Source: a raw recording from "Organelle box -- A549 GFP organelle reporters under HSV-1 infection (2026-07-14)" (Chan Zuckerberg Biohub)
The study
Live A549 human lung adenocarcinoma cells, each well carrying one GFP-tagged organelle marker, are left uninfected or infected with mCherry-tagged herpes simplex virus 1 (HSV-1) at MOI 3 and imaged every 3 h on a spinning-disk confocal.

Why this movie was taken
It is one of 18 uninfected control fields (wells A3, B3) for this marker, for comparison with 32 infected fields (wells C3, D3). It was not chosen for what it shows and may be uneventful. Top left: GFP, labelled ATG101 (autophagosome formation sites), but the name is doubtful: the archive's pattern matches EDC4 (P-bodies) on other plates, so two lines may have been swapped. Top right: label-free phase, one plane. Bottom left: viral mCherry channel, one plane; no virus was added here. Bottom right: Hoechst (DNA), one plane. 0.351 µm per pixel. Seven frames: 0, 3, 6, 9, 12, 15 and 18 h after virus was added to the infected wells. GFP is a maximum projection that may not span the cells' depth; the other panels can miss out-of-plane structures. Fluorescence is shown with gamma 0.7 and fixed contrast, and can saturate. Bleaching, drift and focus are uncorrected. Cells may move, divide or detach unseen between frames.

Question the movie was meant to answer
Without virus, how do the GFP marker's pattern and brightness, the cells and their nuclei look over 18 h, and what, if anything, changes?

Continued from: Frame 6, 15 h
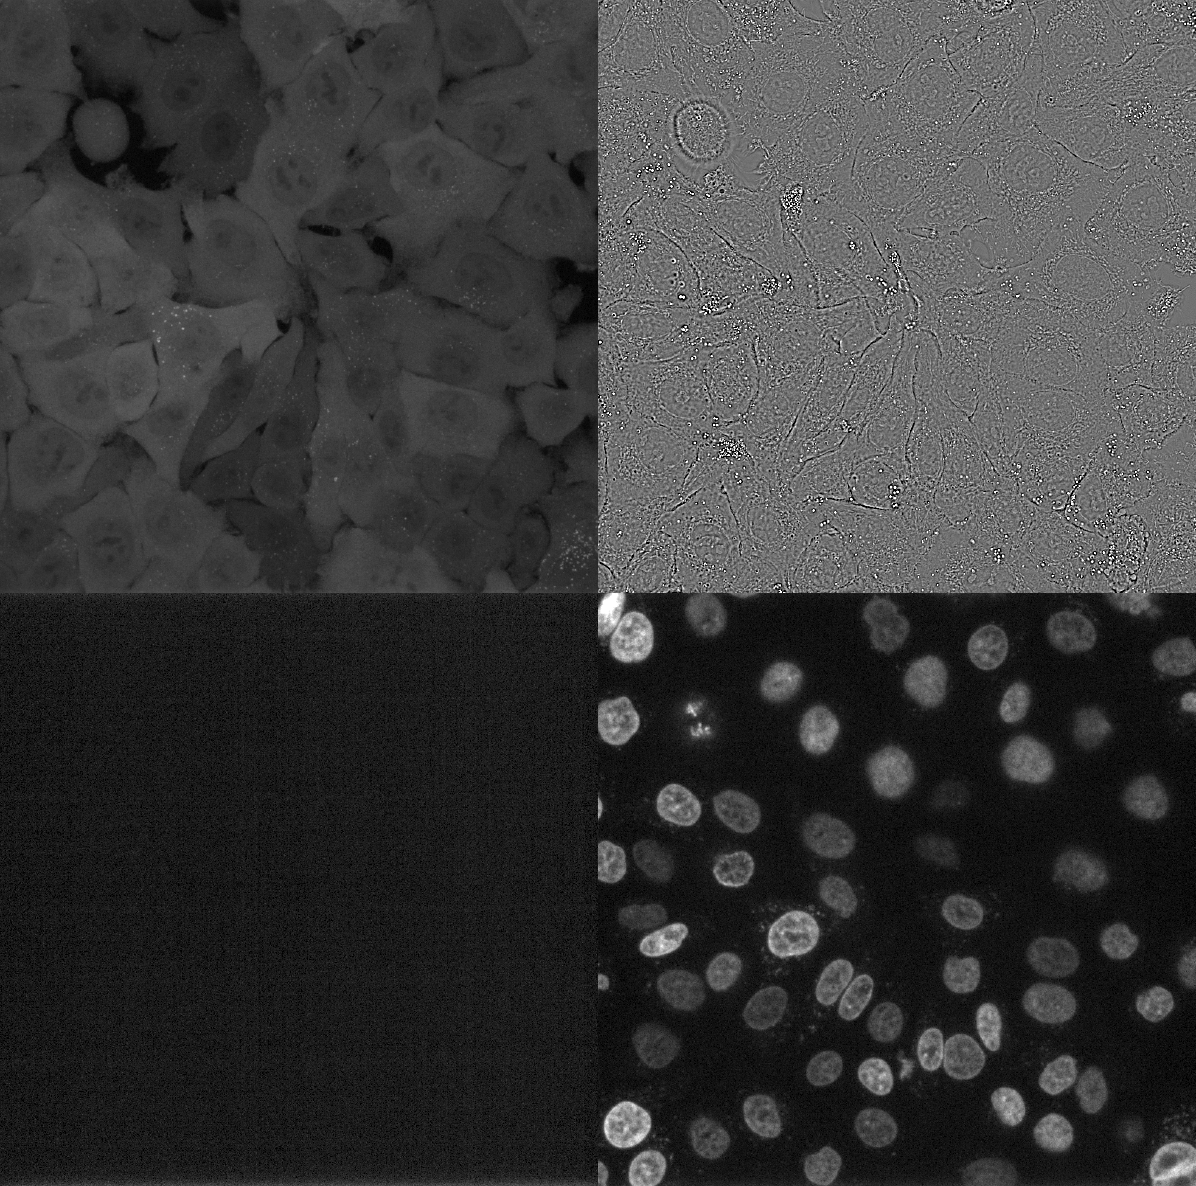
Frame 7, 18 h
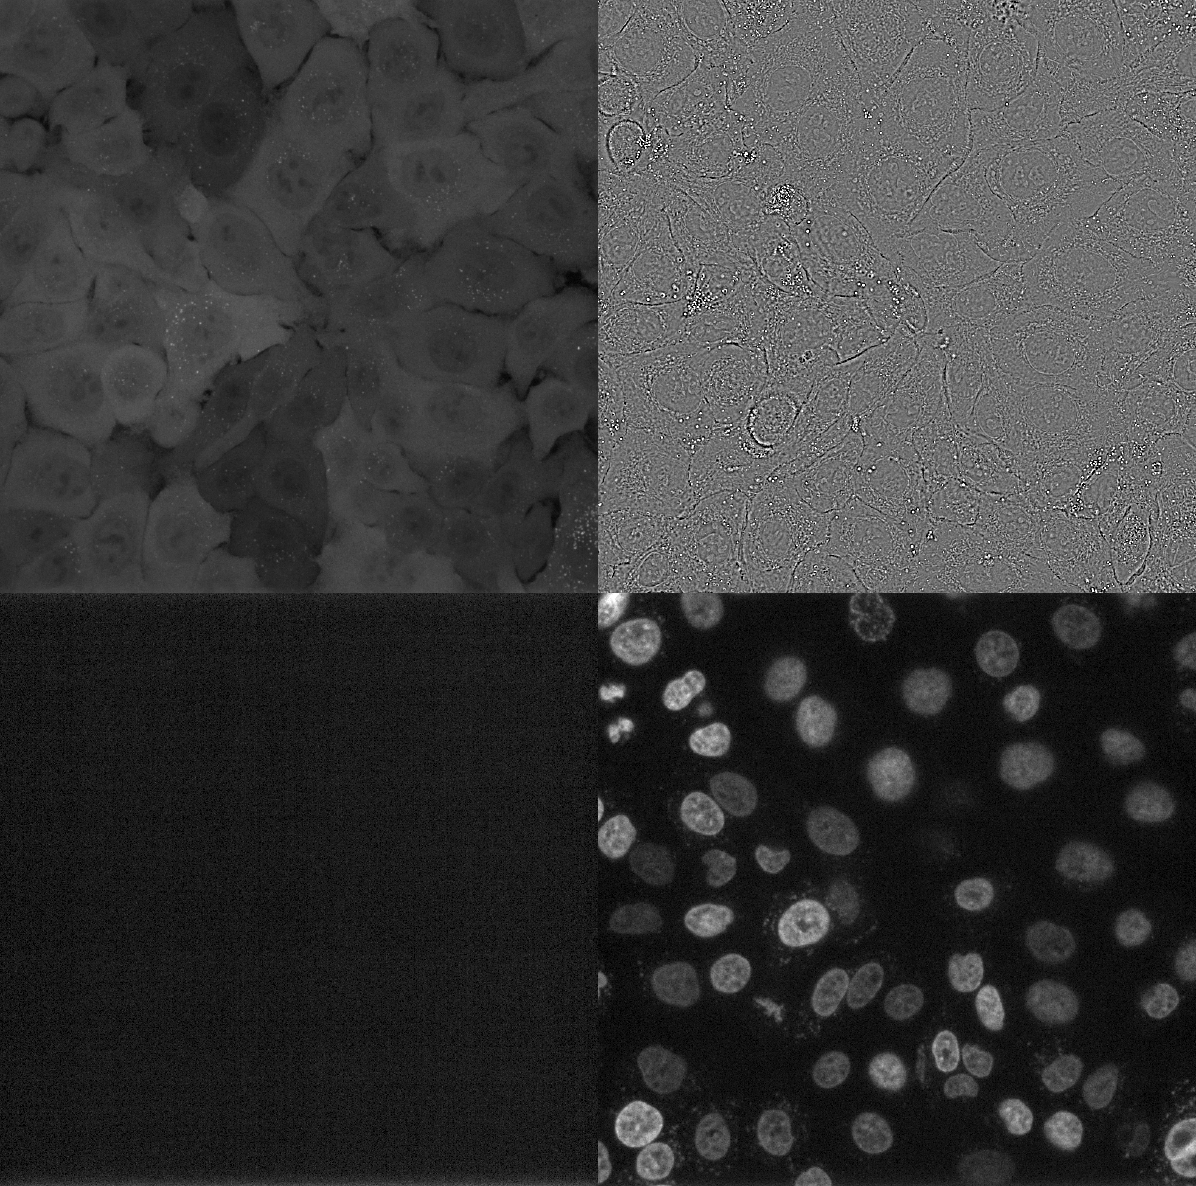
The uninfected culture is still cycling at 18 h, even as it approaches confluence. The rounded upper-left mitotic cell has divided: two bright nuclei, one lobed, now sit in spreading cells that have filled its halo, which rules against apoptosis. A small, dim DNA body between them may be a micronucleus from a lagging chromosome, though one plane cannot prove it. At the left edge, a neighbour has split its chromatin into two compact masses in paired rounded cells, so it is in late anaphase or telophase. The left-centre nucleus with a condensed rim at 15 h, probably prophase, has given way to two small, indented ones. In the lower centre, one large smooth nucleus has likewise been replaced by two small ones, probably another division unseen between frames. Another cell has rounded around a bar of chromatin, most likely a metaphase plate, and a beaded nucleus at the top is probably entering prophase; that cell still carries a cluster of GFP puncta.

The metaphase cell's few possible puncta are too faint to separate from noise, so it neither proves nor excludes their loss in mitosis. Interphase puncta remain sparse and uneven, close to their 15 h density, so marker identity stays unresolved. Viral mCherry is absent.

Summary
Uninfected A549 cells spread, migrated and divided until cells covering about 70% of the field at 0 h had nearly closed their gaps at 18 h. The GFP protein was shared between a diffuse pool and puncta, consistent with either autophagosome initiation sites (ATG101) or P-bodies (EDC4). Puncta per cell area fell about fourfold between 0 and 3 h, then stayed sparse with a brief rise at 12 h. The diffuse pool dimmed by about a fifth in the first interval and was then steady, so bleaching is not the main story. Relief of handling stress could disperse the protein, but this is a guess.

Division ran throughout, and countable nuclei rose from about 52 to 71. A rounded cell at 0 h gave way to two adjoining nuclei at 3 h. At 6 h one cell was in prophase and another held condensed chromosomes, and both were replaced by daughter pairs by 9 h. More divisions followed at 12, 15 and 18 h, and probable prophase, metaphase and anaphase or telophase cells coexisted at 18 h. Rounded mitotic cells at 0, 6 and 15 h kept some faint puncta, and the two seen beforehand had lost about half. Fragmented DNA near the top edge suggests limited background death.

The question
Largely answered for this field. Without virus, most cells stayed attached and kept cycling, their nuclei were mainly smooth ovals, and the sheet approached confluence (0, 6, 9 and 18 h). Dividing cells also produced compact, lobed or beaded nuclei, so these shapes alone should not be credited to HSV-1. The mCherry channel remained empty. The early loss of puncta also occurred in three other control fields across both wells, and in one infected field before its mCherry rose, so it should not be credited to the virus. High puncta counts at 12 h also recurred in those control fields. Surviving puncta stayed equally sharp, and the pool fell far less than the puncta, so defocus and bleaching explain the loss poorly. The movie cannot say what caused it or identify the marker.

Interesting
1. A left-central cell kept one large, bright nucleus without visibly dividing. By 6 to 9 h it had prominent GFP puncta and extranuclear Hoechst dots, as did a lower-right cell, and the Hoechst dots were faintly present from 0 h. The two kinds of dot share the perinuclear zone but mostly do not coincide. The Hoechst dots could be lysosomal dye, autofluorescence, engulfed DNA or mycoplasma. The association is suggestive only. Test untagged cells, LAMP1, EDC4 and mycoplasma PCR.

2. From 0 h on, many nuclei contain dark, nucleolus-like patches within diffuse GFP, so the protein probably enters the nucleoplasm, although a projection can add cytoplasm above it. This does not favour ATG101: GFP-tagged EDC4 has also been seen in nuclei (PMC5840268). Mitotic puncta are a second weak clue, since EDC4-containing P-bodies disperse in mitosis in U2OS cells (PMC3534667), but autophagosome initiation is repressed then too (PMC7138195). Persistent dots could be autofluorescent or stable aggregates. Test by western blot, sequencing and single-plane imaging.

3. The ragged, very bright DNA at upper left at 0 h belonged to one large, blebbed nucleus that can be followed to mitosis at 15 h and to a daughter pair with a possible micronucleus at 18 h. An abnormal genome may have missegregated. Confidence is good in the lineage and low in the micronucleus. Test with rapid H2B z-stacks, centromere staining and lamin staining.

